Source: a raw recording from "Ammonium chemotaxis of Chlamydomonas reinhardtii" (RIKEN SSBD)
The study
A Petri dish assay tests whether this swimming green alga responds to ammonium. Cells in ammonium-free liquid about 2 mm deep share a 100 mm dish with two 20 mm agarose blocks, one with 21 mM NH4Cl and one with none; a gradient develops by diffusion over 24 h. The collection compares wild-type strains, motility, phototaxis and ammonium-transport mutants and AGG1 transgenic lines.

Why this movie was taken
It is one of three low-density recordings of CC-124 (agg1-), nominally 10^5 cells/ml, kept dark between photos. Colour photos from above show four dishes (2 x 2). Green is the algae's own pigment and reflects local density, from movement or growth; single cells are not resolved and green is faint. Each dish has a bottom block, inferred ammonium-free, and another, the inferred source: top (both left dishes), left (upper right) or right (lower right). Whether one left dish is a no-ammonium control is unknown. Frames 1, 2, 3, 5 and 9 are at 0.0, 2.4, 6.0, 12.1 and 24.8 h; the rest are black. About 240 um/pixel (estimated). Dishes were cropped, centred and rescaled; small shifts remain, and exposure, tint and glare vary.

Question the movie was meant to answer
At low density in the dark, does the distribution of algae change relative to the two blocks, and if so when and where?

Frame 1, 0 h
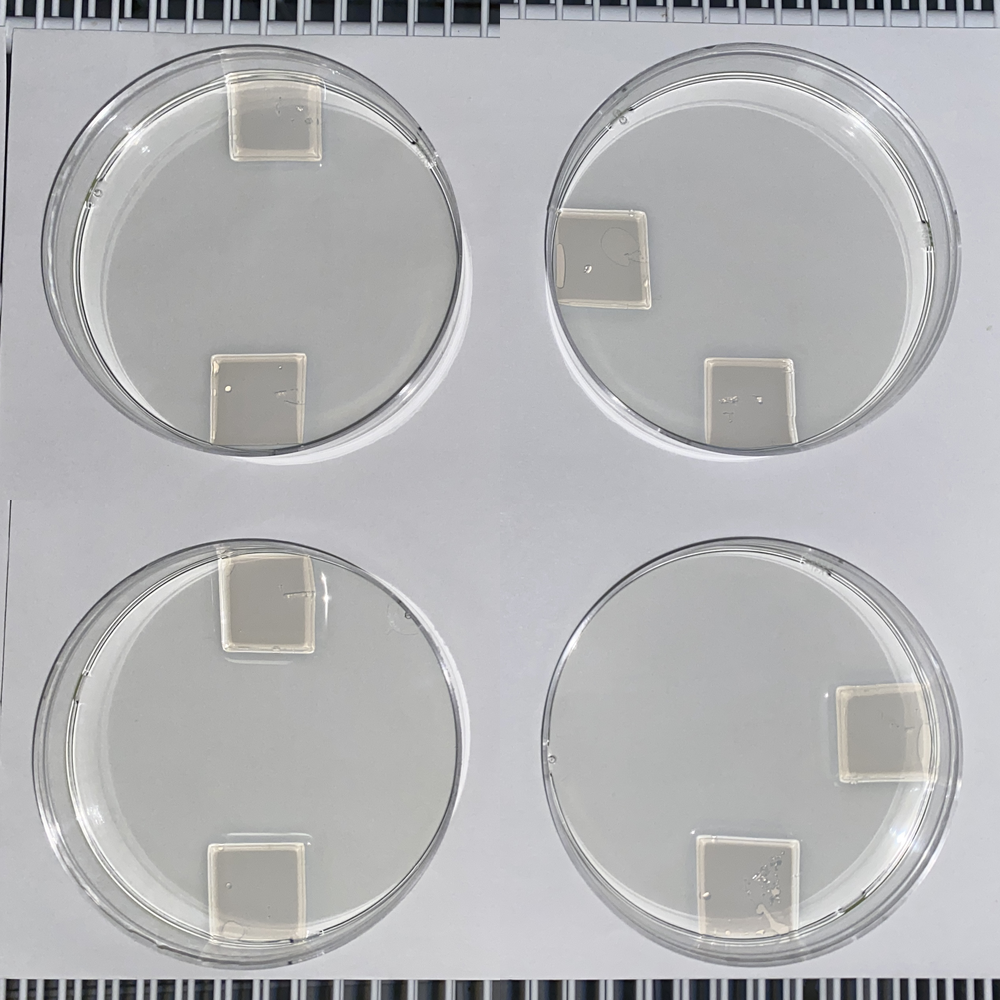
Each dish holds a population of Chlamydomonas, single green algae that swim with two flagella at roughly 100 µm/s, as known from other work, so a cell could cross centimetres within minutes if it kept its heading. Ammonium is their preferred nitrogen source and enters through dedicated transporters. To find a source, a cell must sense concentration and bias its flagellar steering; without that bias its path is close to a random walk that keeps the population mixed. One agarose block is expected to leak ammonium, which by diffusion alone spreads only a centimetre or two in a day, so the gradient, rather than swimming speed, probably limits how far the cue reaches. The ammonium-free block controls for the gel itself. CC-124 carries agg1-, an allele linked to negative phototaxis; darkness between photos largely removes that competing cue.

At 0 h the population shows no detectable preference. The liquid is an even, nearly colourless tone around both blocks in all four dishes, with no chlorophyll-green band at any gel edge. That fits dispersed cells at about 10^5 per ml, only some 2 × 10^4 beneath each square centimetre of surface. Faint accumulation could be missed, and motility cannot be judged. Later green could come from gathering, settling or growth, so its location relative to the two blocks will matter.

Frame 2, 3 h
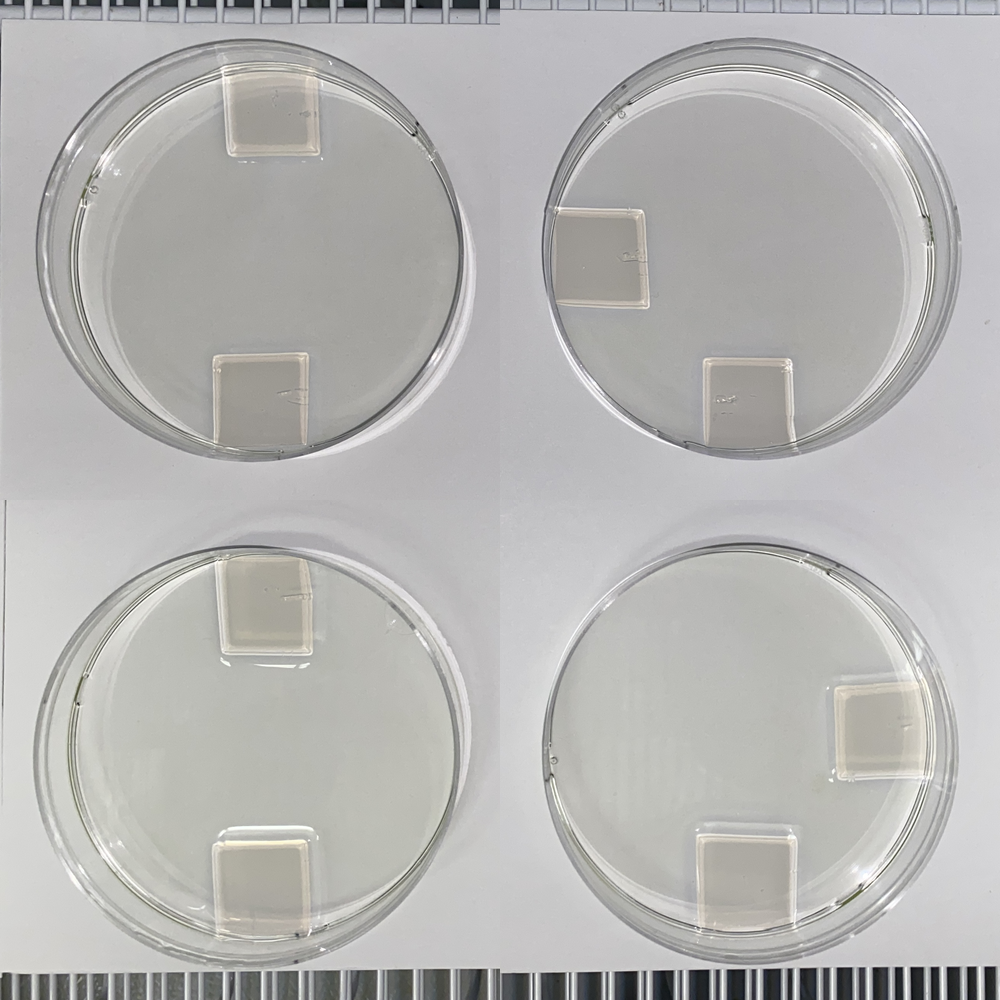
The algae have gathered very little by this second photo, nominally about 2.4 h. No dish has a chlorophyll-green band at a gel edge or a depleted zone. The one local change is in the lower right dish: a faint, grainy, brownish-green patch about 3 by 5 mm now lies a few millimetres off an inner corner of the inferred source, where the liquid was clear at setup. It is probably a small group of algae settled or clumped together, and a single faint patch cannot show why they are there. The lower dishes also look slightly greener throughout, gel and liquid alike, which fits a tint change between photos better than more algae; greenish lines along their rims cannot be separated from edge optics.

Ammonium diffusing through still liquid should have travelled only about half a centimetre by now, so most cells probably still lack a steep gradient to steer by, although the patch lies within that reach. Random swimming, if the flagella are active, would keep the rest mixed. Even a biased minority near the source could remain too sparse to colour the water at this density. Little growth is expected in a few dark hours. The result therefore rules out strong, rapid gathering, but not weak chemotaxis.

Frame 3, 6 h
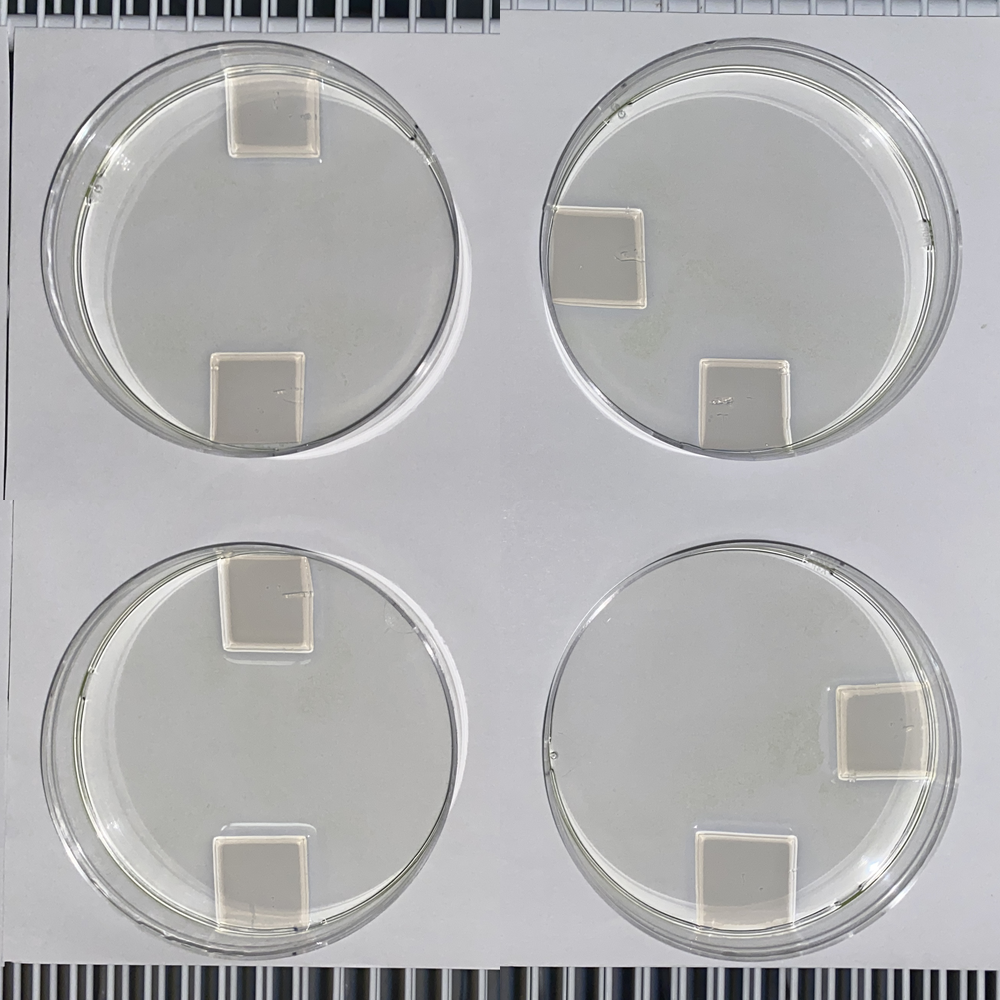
The algae are now distributed unevenly: faint, grainy green patches mottle liquid that was almost uniform at the previous photo. Growth alone would probably green the dish more evenly over a few dark hours, so local redistribution is more likely, and the grain suggests cells settled or clumped on the dish floor.

The pattern hints at ammonium attraction without proving it. In the lower right dish, the clearest patch faces the inferred source, beginning about 0.4 cm from its edge and reaching about 1.5 cm. In the upper right, patches lie off the source's inner side and between the two blocks. Diffusing ammonium should reach roughly a centimetre by now, so cells there could be sensing the advancing gradient and biasing their swimming.

Other patches weaken that reading. The lower right patch trails away from the source to pass about 1 cm in front of the ammonium-free block. In the upper left, the mottling is clearest beside the inferred ammonium-free block; in the lower left, it is weak and scattered below and beside the inferred source. Settling, clumping or currents in the shallow liquid could also concentrate cells. No dish yet shows a band against a gel or a clearly depleted zone.

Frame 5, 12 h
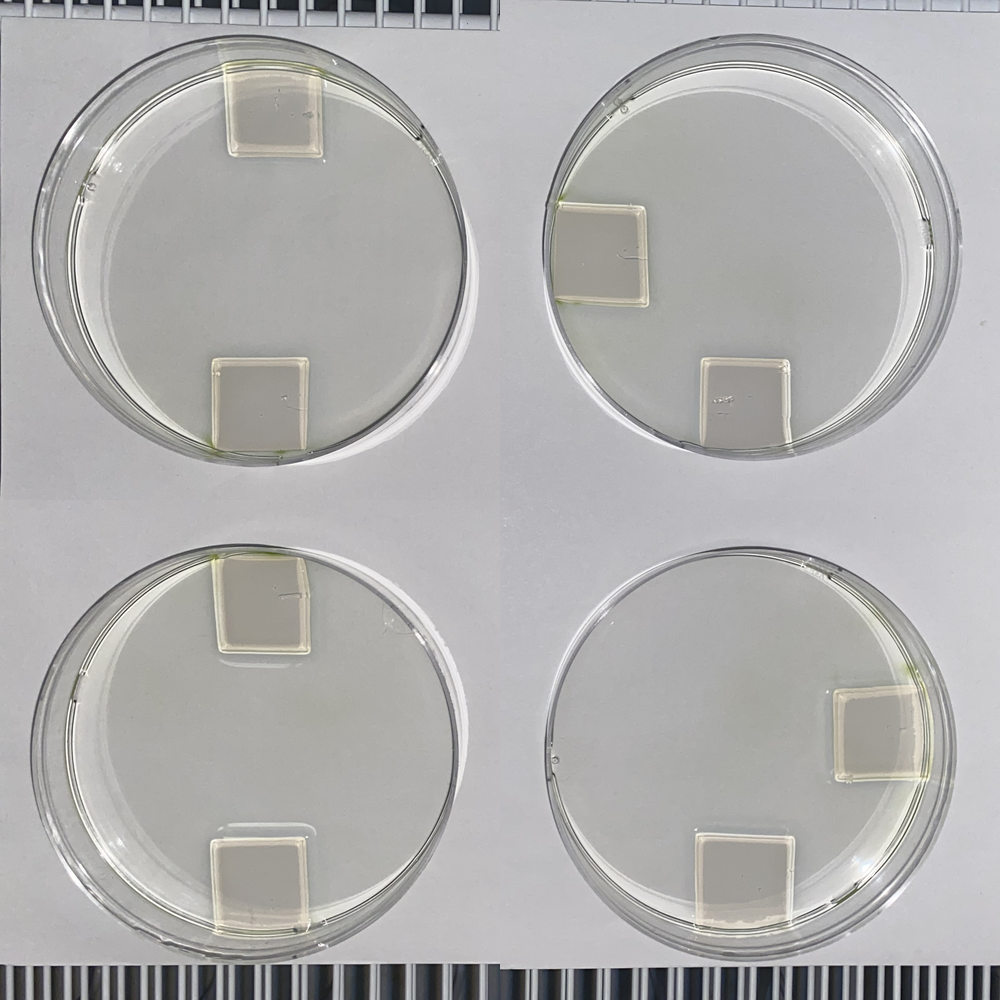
The algae have begun to collect where gel meets dish wall, mostly at the inferred sources. In the lower left and both right dishes, chlorophyll green newly marks the source's rim-side corners or edge, with little or none at the ammonium-free block. Local concentration this sharp within about six dark hours points to cells arriving and staying rather than growth alone. Ammonium leaking into these narrow wedges of liquid is probably diluted slowly, so cells steering up the gradient could end there.

The upper left dish complicates this: green marks wall-side corners of both blocks, about equally. Crevices may trap swimmers by themselves, through wall contact or a liquid film, or this dish may be the control; the frames cannot decide. In the lower right, a fainter streak also follows the wall for 2-3 cm away from the source.

The grainy patches seen at 6 h are gone, but not all of their algae have left the open liquid. In the lower right a smooth green haze still lies in front of the source, at perhaps two-thirds of the earlier tint, and a fainter one persists in the upper right; in the upper left the mottling has faded. Clumped or settled cells have probably dispersed back into the water, while some may have moved on to the wall. No broad depleted zone is visible.

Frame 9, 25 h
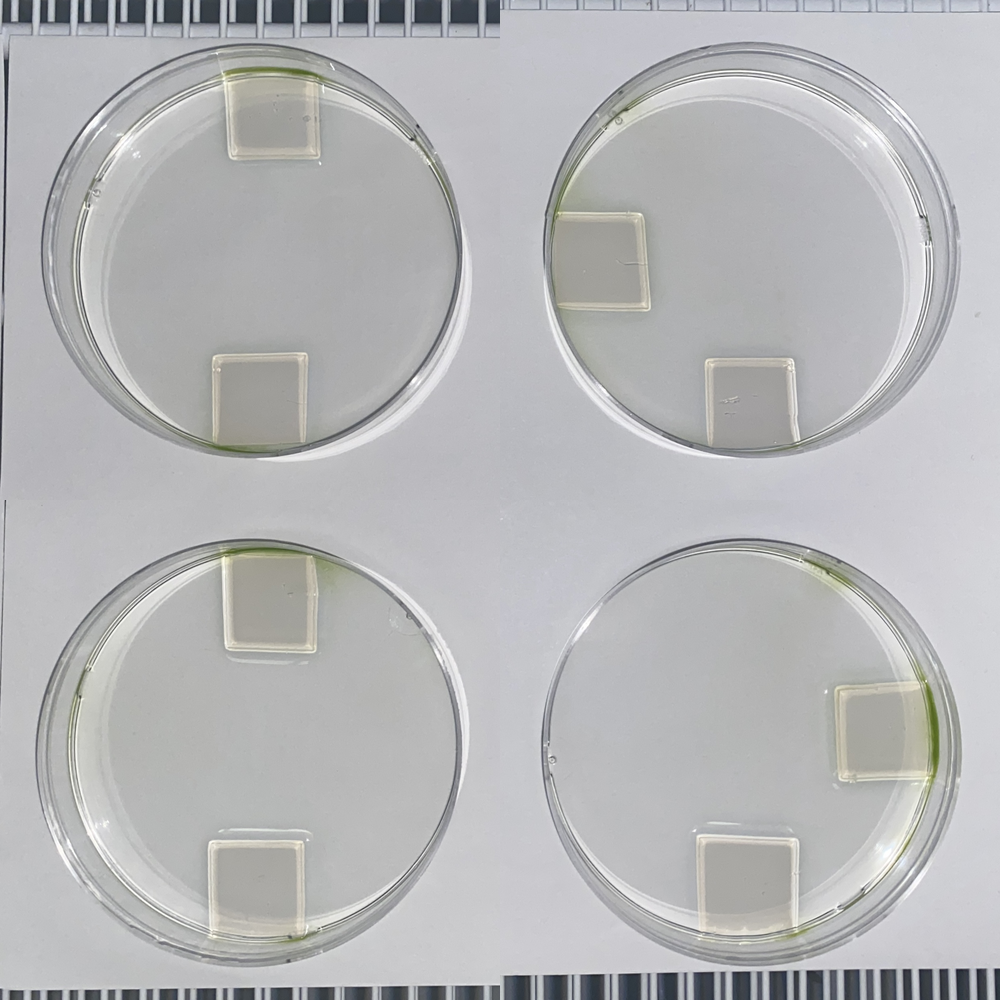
The algae have kept gathering between gel and dish wall, so the wall-side corners marked at 12 h have become denser accumulations, about sixfold larger in area at the sources. Both lower dishes favour the inferred source: a continuous chlorophyll-green band lines its wall side, strongest in the lower right, where it fills the lens of liquid between straight gel and curved wall; the ammonium-free block has only traces at a corner. In the upper right, the accumulation is paler but just as one-sided, with green along the wall beside the source.

Attraction to leaking ammonium, retained in the confined space, could produce this bias. Over this longer interval, division of cells already there could also thicken the bands, if the medium supports dark growth.

Ammonium cannot be the whole explanation. The source's inner faces, also exposed to leaking ammonium, carry at most a faint tint; both right dishes have a separate patch on the wall roughly 3 cm away, denser in the lower right; and the upper left dish has bands behind both blocks, as a no-ammonium control might. Wall trapping therefore probably contributes, as Chlamydomonas in small circular chambers also prefers to swim along the boundary (PMC9683786). The open liquid looks slightly less green, but the tint shift prevents calling it depletion.

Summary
Chlamydomonas swims fast but turns often, so an unbiased population spreads centimetres over hours (effective diffusivity about 4 × 10^-4 cm²/s, PMC5471259). Ammonium spreads more slowly still and probably limits any response; a cell must sense the gradient and bias its flagellar steering, which wild-type cells do by changing their beat pattern less often when swimming up it (PMC11621555). The population looked evenly dispersed at 0 h and nearly so at 2.4 h, when one small patch had appeared near the lower right source. By 6.0 h the algae formed faint, grainy patches in open liquid, some near the inferred sources and some not. By 12.1 h the grain was gone, a smooth haze remained in the right dishes, and chlorophyll green appeared where gel meets dish wall, mainly at the inferred sources. By 24.8 h these accumulations were denser: the lower dishes had bands behind the source, strongest in the lower right; the upper right was paler but equally one-sided; the upper left had bands behind both blocks, the upper one stronger. Cells probably arrived by biased or random swimming and were retained in the narrow gel-wall space. Later division may have added to the green, and the photos cannot separate growth from arrival.

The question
The distribution does change. It is undetectable at 0 h, barely detectable at 2.4 h, patchy at 6.0 h, clearly localized by 12.1 h and strongest at 24.8 h. Three of four dishes favour the inferred source, consistent with ammonium attraction at low density in the dark. The movie answers when and where fairly well, but the cause only partly. The upper left dish greens behind both blocks, and does so in the two companion low-density recordings too, so that position probably held two like blocks, perhaps as a control; the frames cannot say which kind. The source bias of the lower left dish recurs in both companions, but the right dishes are less reliable: in one, the upper right source gathers almost nothing and the lower right greens at least as much behind the ammonium-free block. No depletion is measurable. The ammonium-free block is always at the bottom, so dish tilt, stray light or the oblique view of the walls could favour the other block. The 12.1 and 24.8 h frames carry the evidence.

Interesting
1. The algae accumulate behind the blocks, leaving the inner faces with at most a faint tint. The lens of liquid between gel and wall could retain ammonium, trap swimmers or hold a liquid film. The pattern is clear; the cause is uncertain. Moving blocks away from the wall, with ammonium-free pairs as controls, would test this.

2. The open-liquid patches at 6.0 h lose their grain by 12.1 h while part of their tint remains as a smooth haze in the right dishes. They could be bioconvection, settling clumps that later disperse, or an early response to the advancing gradient. I am moderately sure they are algae, and unsure of the mechanism. Frequent infrared imaging, with nonmotile cells and shallower liquid for comparison, could distinguish these.

3. Both right dishes show green on the wall centimetres from the source at 24.8 h, on the side away from the ammonium-free block; in the lower right a faint wall streak was already there at 12.1 h. Cells may follow or stick to walls, or tilt or residual light may gather them. I am fairly sure of the lower right patch, less of the fainter upper right one. Rotating dishes, levelling them and tracking cells near walls would help; chlorophyll measurements with cell counts would separate growth from arrival.

